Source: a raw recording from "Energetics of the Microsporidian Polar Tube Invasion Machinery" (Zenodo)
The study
The authors film live spores of the microsporidian Anncaliia algerae in a polar tube firing (germination) assay; the polar tube is the parasite's invasion apparatus. Methylcellulose is added at 0, 0.5, 1, 2, 3 or 4% to raise the viscosity of the medium.

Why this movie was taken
It is one of many recordings collected to compare spores across these conditions, here spore 8 of the 0% methylcellulose control. There is one greyscale channel of high-speed transmitted light (exact contrast method uncertain) and no fluorescent marker; brightness reflects refraction and focus. There are 214 frames, 7.59 ms apart (about 132 per second), covering 0 to 1.62 s. The field is 43.3 by 42.2 µm, at 0.1524 µm per pixel; no scale bar or clock is printed. Time 0 is only the clip start; the germination trigger, its timing and the temperature are unknown. The authors cropped the clip in space and time around one spore, but which one is not marked, and other spores and tubes may be in view. Light smoothing and a fixed nonlinear contrast curve boost faint detail; objects out of the focal plane may be blurred or missed.

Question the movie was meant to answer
In medium without added methylcellulose, what do the spore and its polar tube do over time, and how fast?

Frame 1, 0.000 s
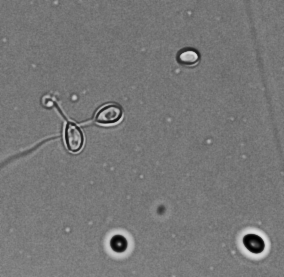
Microsporidian spores of *Anncaliia algerae* are built to inject. Inside a rigid wall of chitin and protein, a long polar tube lies coiled around the sporoplasm, the infectious cell, with a posterior vacuole behind. From other work, germination is thought to raise internal pressure, so the tube bursts through the apex, everts like a turned sleeve to many times the spore's length within about a second, and carries the sporoplasm through its narrow bore. Elongation happens at the tip, so the surrounding fluid, the tube walls and the cargo all resist it. The study raises external viscosity to learn which resistance matters; this control has only the unthickened medium.

The spores here are in different states. The one near the top keeps a uniformly bright, refractile interior, as expected of a dormant, packed spore; two others are too defocused to judge. Two adjacent spores have grey, uneven interiors and tubes at their pointed ends, so both have germinated. One bears a straight tube only about 4–5 µm long, roughly a spore length, ending in a rounded, refractile knob. It may be caught early in firing, or stalled with material at its tip. The neighbour's tube reaches this spore and probably passes beneath it, continuing as the long filament beyond. A faint tube elsewhere comes from an unseen spore.

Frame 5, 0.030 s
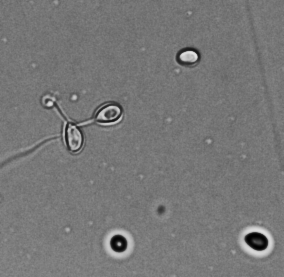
The defocused spore near the field corner, which I had called too blurred to judge, is now the active one and has probably begun to fire. It holds nearly still for about 15 ms, shifts about 0.1 µm by 0.023 s, then jerks roughly 0.45 µm in the last 8 ms, turning by about 13° as its outline becomes longer and more tapered at one end. That is several times the Brownian step expected for a spore this size, and neighbouring spores stay put, so bulk flow or stage movement is unlikely. A plausible cause is the polar tube breaking through the apex: force on the emerging tube would push back on the spore body. The jerk is only partly directed away from the tapered end and partly sideways, so simple recoil does not account for all of it. The new outline could reflect tilting as much as wall deformation, and no tube is yet visible, perhaps because it lies out of focus.

The short tube with the knob has not lengthened. A rapidly firing tube would probably have advanced measurably in 30 ms, so stalled or finished is now likelier than early firing.

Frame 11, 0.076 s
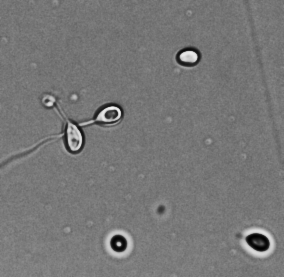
The corner spore is now firing: its polar tube has begun to emerge from the tapered end, identifying that end as the apex. The halo there is unchanged until about 0.053 s, is slightly disturbed at 0.061 s, and carries a faint dark projection at 0.068 s that is clearer by 0.076 s. The projection now reaches roughly 1.5 µm beyond the spore outline. Meanwhile the spore slides about 0.2–0.3 µm the opposite way, much more slowly than in its earlier jerk, as expected if drag on the advancing tube is balanced by recoil of the body.

The jerk therefore preceded visible emergence by some 30 ms, probably marking apical rupture or early eversion hidden by the halo. Averaged over the last 15–25 ms, the tip advances at very roughly 60–100 µm/s, a lower bound if the tube also tilts out of plane.

The short knobbed tube remains unchanged, supporting arrest; brightening of the germinated spores is a focus shift, not refilling.

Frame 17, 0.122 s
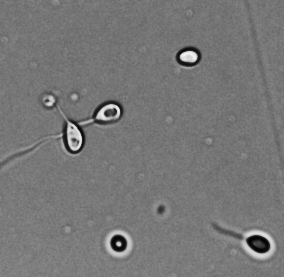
The corner spore's polar tube keeps everting at an almost steady rate, so the driving force is outlasting the initial rupture. Its tip advances about 4 µm in 46 ms, averaging roughly 90 µm/s. Steps between frames range from about 50 to 130 µm/s, but the blurred tip makes those differences unreliable. The visible tube now reaches about 6 µm from the apex, somewhat longer than the spore.

After 0.106 s the leading part bends while the part behind keeps nearly its original line. That fits growth by eversion at the tip, with the tube already laid down staying put, though a stiff tube pushed from its base and deflected could look similar.

The spore body recoils only about 0.3 µm. Its outline does not visibly shrink, as expected: so narrow a tube, which looks thickened by defocus, holds a tiny fraction of the spore's volume. No cargo is visible inside it. The knobbed tube still does not lengthen.

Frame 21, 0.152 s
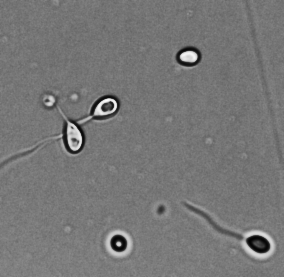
The corner spore's polar tube is now everting faster, so extension is no longer near-steady. Its tip advances about 5.5 µm in 30 ms, roughly 180 µm/s, or twice the earlier average, with the last two steps near 240 µm/s. The tube reaches about 11 µm, more than two spore lengths. Strong internal drive probably continues, although a tube levelling toward the focal plane would also look faster.

The new tube leaves a shallow S-shaped track: its earlier bend stays roughly in place while the tip turns again. The spore body shows no clear recoil. This strengthens the case for tip eversion, because the stationary tube already outside could help anchor the spore.

The germinated spore with the long tube swings about 0.9 µm around its tube, mostly in the first 15 ms, while its neighbour stays put. That is large for Brownian motion; tube flexing or residual internal flow are possible causes. The knobbed tube remains arrested.

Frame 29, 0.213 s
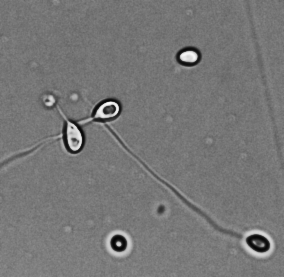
The corner spore's polar tube is now everting at its fastest pace yet, growing from about 11 µm to at least 27 µm where it meets the germinated spore with the long tube. By 0.213 s a faint filament has appeared in line beyond that spore, probably the same tube passing under or over it. If so, the tube is about 33 µm long and the tip averaged roughly 350 µm/s, nearly four times its early speed. Drive must be outpacing resistance even as the tube lengthens, although tilt affects individual steps.

The older tube keeps its bends while new length appears ahead, and the spore body barely moves, further supporting tip eversion. The spore's interior gains a brighter centre while the other defocused spore hardly changes, so contents may be leaving or rearranging, or the body tilting slightly; no cargo is resolved.

The germinated spore turns back and shifts about 0.5 µm toward the firing spore, undoing much of its earlier swing. It is already returning at 0.182 s, when the tip is still roughly 10 µm away, so the arriving tube did not start this movement. Relaxation of its own tube is likelier, though later contact remains possible.

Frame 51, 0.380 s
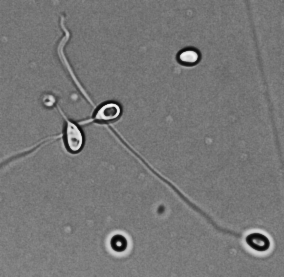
The corner spore's polar tube has switched from its fast phase to slow eversion. The faint filament beyond the germinated spore lengthens in line with the tube, making it very likely that this is the same tube passing under or over that spore. Its tip covers roughly 7 µm by 0.243 s, about 240 µm/s, then only 40–60 µm/s, falling to perhaps 30 µm/s by 0.380 s. The projected tube is now about 47 µm long.

Falling pressure, growing friction along the tube, or nearly exhausted tube stock could each slow it; these frames cannot separate them, and tilt may contribute. The split-looking end at 0.243 s is probably movement or defocus, since one tip follows.

The newest length bends sharply, and one of its bends widens, as if still flexible or pushed against resistance. The older tube straightens slightly and shifts sideways, so it is not rigidly anchored. No cargo has emerged from the tip, and the knobbed tube remains arrested.

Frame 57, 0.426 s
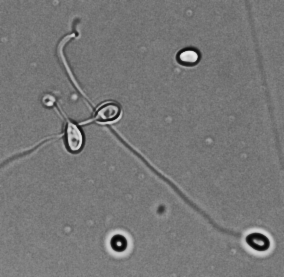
The corner spore's polar tube has nearly stopped gaining projected length and is now buckling near its far end. Between 0.380 and 0.426 s the last bend sharpens into a kink that shifts sideways by about 1.2–1.5 µm, roughly 25–30 µm/s. The terminal segment swings the same way and turns dark and blurred, so it is probably leaving the focal plane. Slow eversion could therefore continue along the viewing axis, unseen. The spot at the kink, bright and then partly dark, is probably tube viewed nearly end-on; cargo there is less likely, because the spot stays with the kink.

The germinated spore crossed by this tube loses its thick dark rim and gains a bright outer edge. The neighbour, the unfired spore and small particles begin to change in step, so a shared focus shift is under way. The crossed spore changes much faster than the others, however, so it is probably also tilting or moving in depth. The flexing tube may be pushing or pulling it, although contact remains unproven. No sporoplasm is visible, and the knobbed tube is unchanged.

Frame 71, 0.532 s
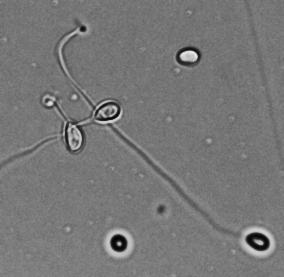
The corner spore's polar tube has largely stopped lengthening in view, while its far end turns out of the focal plane. The kink moves about 1.2 µm by 0.479 s, near 23 µm/s, then only about 0.2 µm over the next 53 ms. Meanwhile the segment beyond it fades to a faint stub, and the dark spot at the kink grows into a round disc about 1 µm wide. Tube standing nearly along the viewing axis would explain both, so eversion could still continue unseen. A bead of cargo arriving at a constriction is a weaker alternative, and no sporoplasm is recognisable.

Behind the kink the tube keeps its broad bend while the older shaft straightens slightly, as if compression is easing. The firing spore stays still and keeps its outline.

The second germinated spore now also loses its dark rim and gains a bright edge. The unfired spore's rim and the small particles change along the same gradual course, so this is a continuing focus shift and says nothing about the spore's contents. The knobbed tube has not lengthened.

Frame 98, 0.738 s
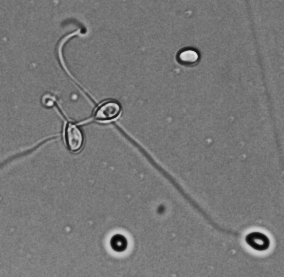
The corner spore's polar tube is still lengthening in view, though only slowly. The segment beyond the kink grows from a stub of about 1.5 µm into a blurred arc of about 4 µm, curling back over the bend. That is 2–3 µm in 0.2 s, or about 12 µm/s. The stub barely changes until about 0.540 s, the fastest gain comes by 0.601 s, and small gains follow. This fits residual tip eversion, probably with little drive left, but the same segment swinging back toward the image plane could account for some or all of it. The arc is dark like the older shaft near the firing spore, so both may lie on the same side of focus. Projected length is now roughly 50 µm.

The kink moves only about 0.3 µm and its dark spot stays there, further favouring steeply tilted tube over travelling cargo. Where the shaft crosses the germinated spore it shifts sideways about 0.5 µm, while that spore's dark rim partly reverses, suggesting tilt or movement in depth. No sporoplasm is visible; the firing spore stays still and the knobbed tube remains arrested.

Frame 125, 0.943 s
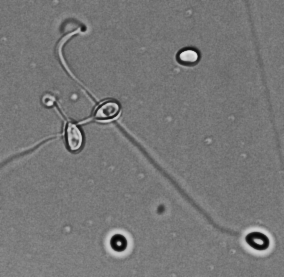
The corner spore's polar tube is still creeping: its terminal arc curls farther round, gaining about 1 µm in 0.2 s, or roughly 5 µm/s. That is less than half the previous rate and nearly two orders of magnitude below the peak. The gain is gradual and clearest after about 0.88 s, as the end turns down into a hook that nearly closes a loop with the shaft. Residual tip eversion fits, but the same tube settling back toward the image plane could also explain it.

The kink drifts only about 0.3 µm and keeps its dark spot, so nothing appears to pass along the tube there. At about 0.79 s the shaft approaching the crossed germinated spore loses some contrast in a single step, and that spore's rim changes within the next frame or two, while the unfired spore and the neighbour stay the same. Tube and spore have probably slipped together in depth, which favours contact between them. From about 0.92 s both germinated spores have darker rims again, but so does the unfired spore, so that later change is a focus shift. No sporoplasm is visible; the firing spore holds still, and the knobbed tube remains arrested.

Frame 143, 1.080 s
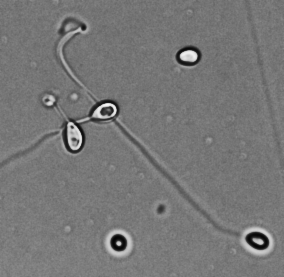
The corner spore's polar tube shows no measurable elongation in this interval. Over 137 ms its terminal arc becomes slightly more angular, but any gain is below about 0.5 µm (under 4 µm/s), no larger than the uncertainty in its blurred end. The kink shifts by only 0.1–0.2 µm with its dark spot still in place, so there is no sign of cargo passing, and the firing spore stays still. A stalled tip does not show that the driving force has gone, because contents inside the tube could be moving unseen.

The spore crossed by the new tube is moving instead. From about 1.012 s it slides roughly 0.4 µm toward its neighbour, which stays in place, and the long filament shifts with it. Elastic relaxation of the tubes or Brownian motion could drive this. Both germinated spores regain thick dark rims, and the crossed spore's inner dark ring becomes clearer. The unfired spore darkens and small particles fade over the same period, so these changes in appearance reflect a shared focus shift, not joint tilting or internal change.

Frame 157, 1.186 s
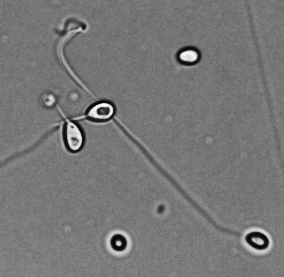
The corner spore's polar tube is still adding visible length: its terminal hook, which had closed back on the shaft, now sends its end outward past it. The visible gain is about 1 µm, built up gradually after roughly 1.1 s, or near 10 µm/s. Residual eversion fits, though the end swinging into focus could mimic it. The kink and its dark spot stay put, the firing spore is still, and no sporoplasm appears.

The crossed germinated spore slides about 0.5 µm toward its pointed end and rotates slightly, mostly between 1.095 and 1.133 s, then settles. Its own tube and the long filament beyond the neighbour swing sideways with it, by up to about 1 µm, which strengthens the view that they are one continuous tube. The neighbour and its arrested knobbed tube stay in place. Elastic relaxation or Brownian rotation of a free spore with its long tube is likelier than renewed firing.

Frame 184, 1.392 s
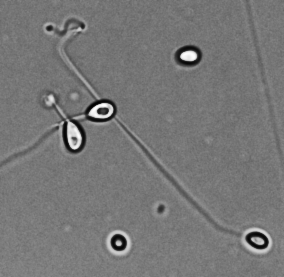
The corner spore's polar tube has probably begun delivering its cargo: a compact dark body about 1 µm across, absent at 1.377 s, is present at the tip by 1.384 s and more distinct at 1.392 s. Until then the end only creeps outward by about 0.7 µm, near 4 µm/s, without such a bead. Its position at the open end, some 1.3 s after emergence began, suits sporoplasm squeezing out and rounding up as a droplet, though tube turning end-on could look similar.

In the last step the shaft straightens on both sides of the crossed germinated spore, shifting sideways about 0.5 µm, while its far bend sharpens. Both germinated spores barely move, so the tube itself is being tensed or pressurised, perhaps by cargo passing through. No moving bulge is resolved, and the firing spore's outline is unchanged.

If this is sporoplasm, drive for transport has outlasted most elongation. The knobbed tube remains arrested.

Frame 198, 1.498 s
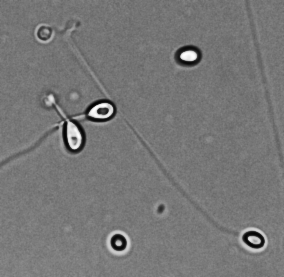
The corner spore is delivering its sporoplasm: the small body at the tube tip swells into a rounded, ringed droplet about 2–2.5 µm across by 1.498 s. If spherical, it has gained roughly tenfold in volume in 0.1 s, with the largest visible change between 1.445 and 1.460 s. This makes a tube merely turning end-on unlikely.

Meanwhile the tube empties from the spore outward. The shaft loses more than half of its contrast, halfway gone about 10 µm from the firing spore by roughly 1.42 s, near the crossed spore by about 1.435 s, and beyond it by about 1.445 s. The other spores and the adjacent particle stay equally sharp, so focus drift cannot explain it. The order fits the tail of the cargo passing at several hundred µm/s, with the tube narrowing behind it; in *Vairimorpha necatrix*, cargo-filled tubes are wider than empty ones (PMC10931468).

The shaft straightens and shifts about 1–1.5 µm sideways near the crossed spore, the terminal loop shrinks, and from about 1.43 s the firing spore slides roughly 0.5 µm toward its tube. Together these suggest tube shortening and tension, probably elastic recoil after emptying; shortening after cargo release is known in microsporidia (PMC10468886). Both germinated spores and the knobbed tube hardly move.

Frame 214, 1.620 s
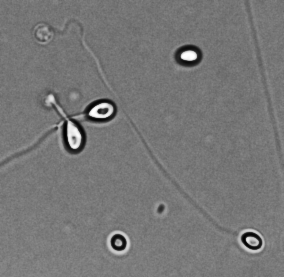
The corner spore's polar tube is a drained, flexible filament with its sporoplasm outside, and it suddenly relaxes. Until 1.597 s the far shaft stays straight and the firing spore creeps about 0.4 µm toward it, as expected if tension persists. Within the next 8 ms the shaft swings roughly 1.5–2 µm sideways, from over or under the crossed germinated spore to beside it, and goes wavy, while the terminal loop opens into an arch; it then holds that shape to 1.620 s. Elastic release of a snagged or self-crossed loop is the likeliest cause. Renewed eversion is less likely, since the droplet stays in place. The kink's dark spot disappears in the opened arch, supporting steeply tilted tube over lodged cargo.

The droplet grows only slightly, to about 2.5 µm, so delivery is nearly complete. It turns paler and granular, perhaps through water uptake or spreading, though a focus shift that also thickens the unfired spore's rim contributes. In this control, then, most elongation took about 0.2 s, whereas cargo appeared some 1.3 s after emergence.

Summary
A microsporidian spore infects by firing its coiled polar tube outward and sending the sporoplasm through it. In this clip one *A. algerae* spore, near the field corner, completes that sequence. It jerks about 0.45 µm at 0.03 s, probably as its apex ruptures, and shows a tube by 0.068 s. The tube first advances at about 90 µm/s, then accelerates to roughly 350 µm/s between 0.152 and 0.213 s. It slows to 30–60 µm/s by 0.38 s, at about 47 µm projected length. Older bends mostly stay put while new length appears ahead, consistent with eversion at the tip. From about 0.4 s the far end kinks, leaves the focal plane and creeps at 4–12 µm/s, with a pause near 1.0 s. A small body appears at the tip at 1.384 s and swells to about 2.5 µm, very probably the sporoplasm. As it swells, the tube pales from the spore toward the tip between about 1.40 and 1.46 s, as if the last cargo were leaving. The tube straightens and draws the spore along, then abruptly relaxes at about 1.6 s. The two germinated spores only shift, the knobbed tube stays arrested, and the spore with the bright interior remains unfired.

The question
The movie answers the question clearly for the order of events and partly for speed. Without methylcellulose, the tube covers most of its length within about 0.3 s of emerging (0.068–0.380 s), with tip speed averaging near 350 µm/s at its fastest (0.152–0.213 s). A long slow phase follows, and probable sporoplasm appears about 1.3 s after emergence, then is delivered within roughly 0.1 s. This is close to published values for *A. algerae*, up to 300 µm/s and about 1.6 s for the whole process (PMC10468886). Speeds are projected: tilt, the hidden stretch under or over the germinated spore, and the out-of-focus end limit them. The peak relies on linking the tube across that spore, which the continuous tube at 1.620 s supports. The trigger time is unknown, and one control spore cannot show how viscosity matters.

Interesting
1. Cargo emerges about 1 s after fast elongation ends, yet is then delivered in under 0.1 s. A pause between elongation and release is known in other microsporidia (PMC10931468). Its length varies: another control spore released cargo about 0.65 s after emergence, and a third released none in its 2.5 s clip. I am fairly sure of the delay, less of its cause. Labelling nuclei and sporoplasm membrane during high-speed imaging would show where cargo waits.

2. The tube seems elastic: around delivery it thins, straightens and draws the spore toward it, then goes slack. The loss of contrast runs from spore to tip in about 0.05 s while the unfired spore looks the same, so focus does not explain it, and another control spore repeats it. True width is not resolved by light, however. A fluorescent tube-protein label and a cargo label imaged together could measure width and length before and after delivery.

3. A 2.3–2.6 µm sphere holds about 6–9 µm³, a large part of the spore's apparent outer volume of roughly 12 µm³, yet the spore does not visibly collapse. Water probably replaces lost contents, and the sporoplasm may swell after release. Certainty is low, since the spore is defocused and the droplet could be flattened. Volume imaging with a membrane dye, at several external osmolarities, would test this.

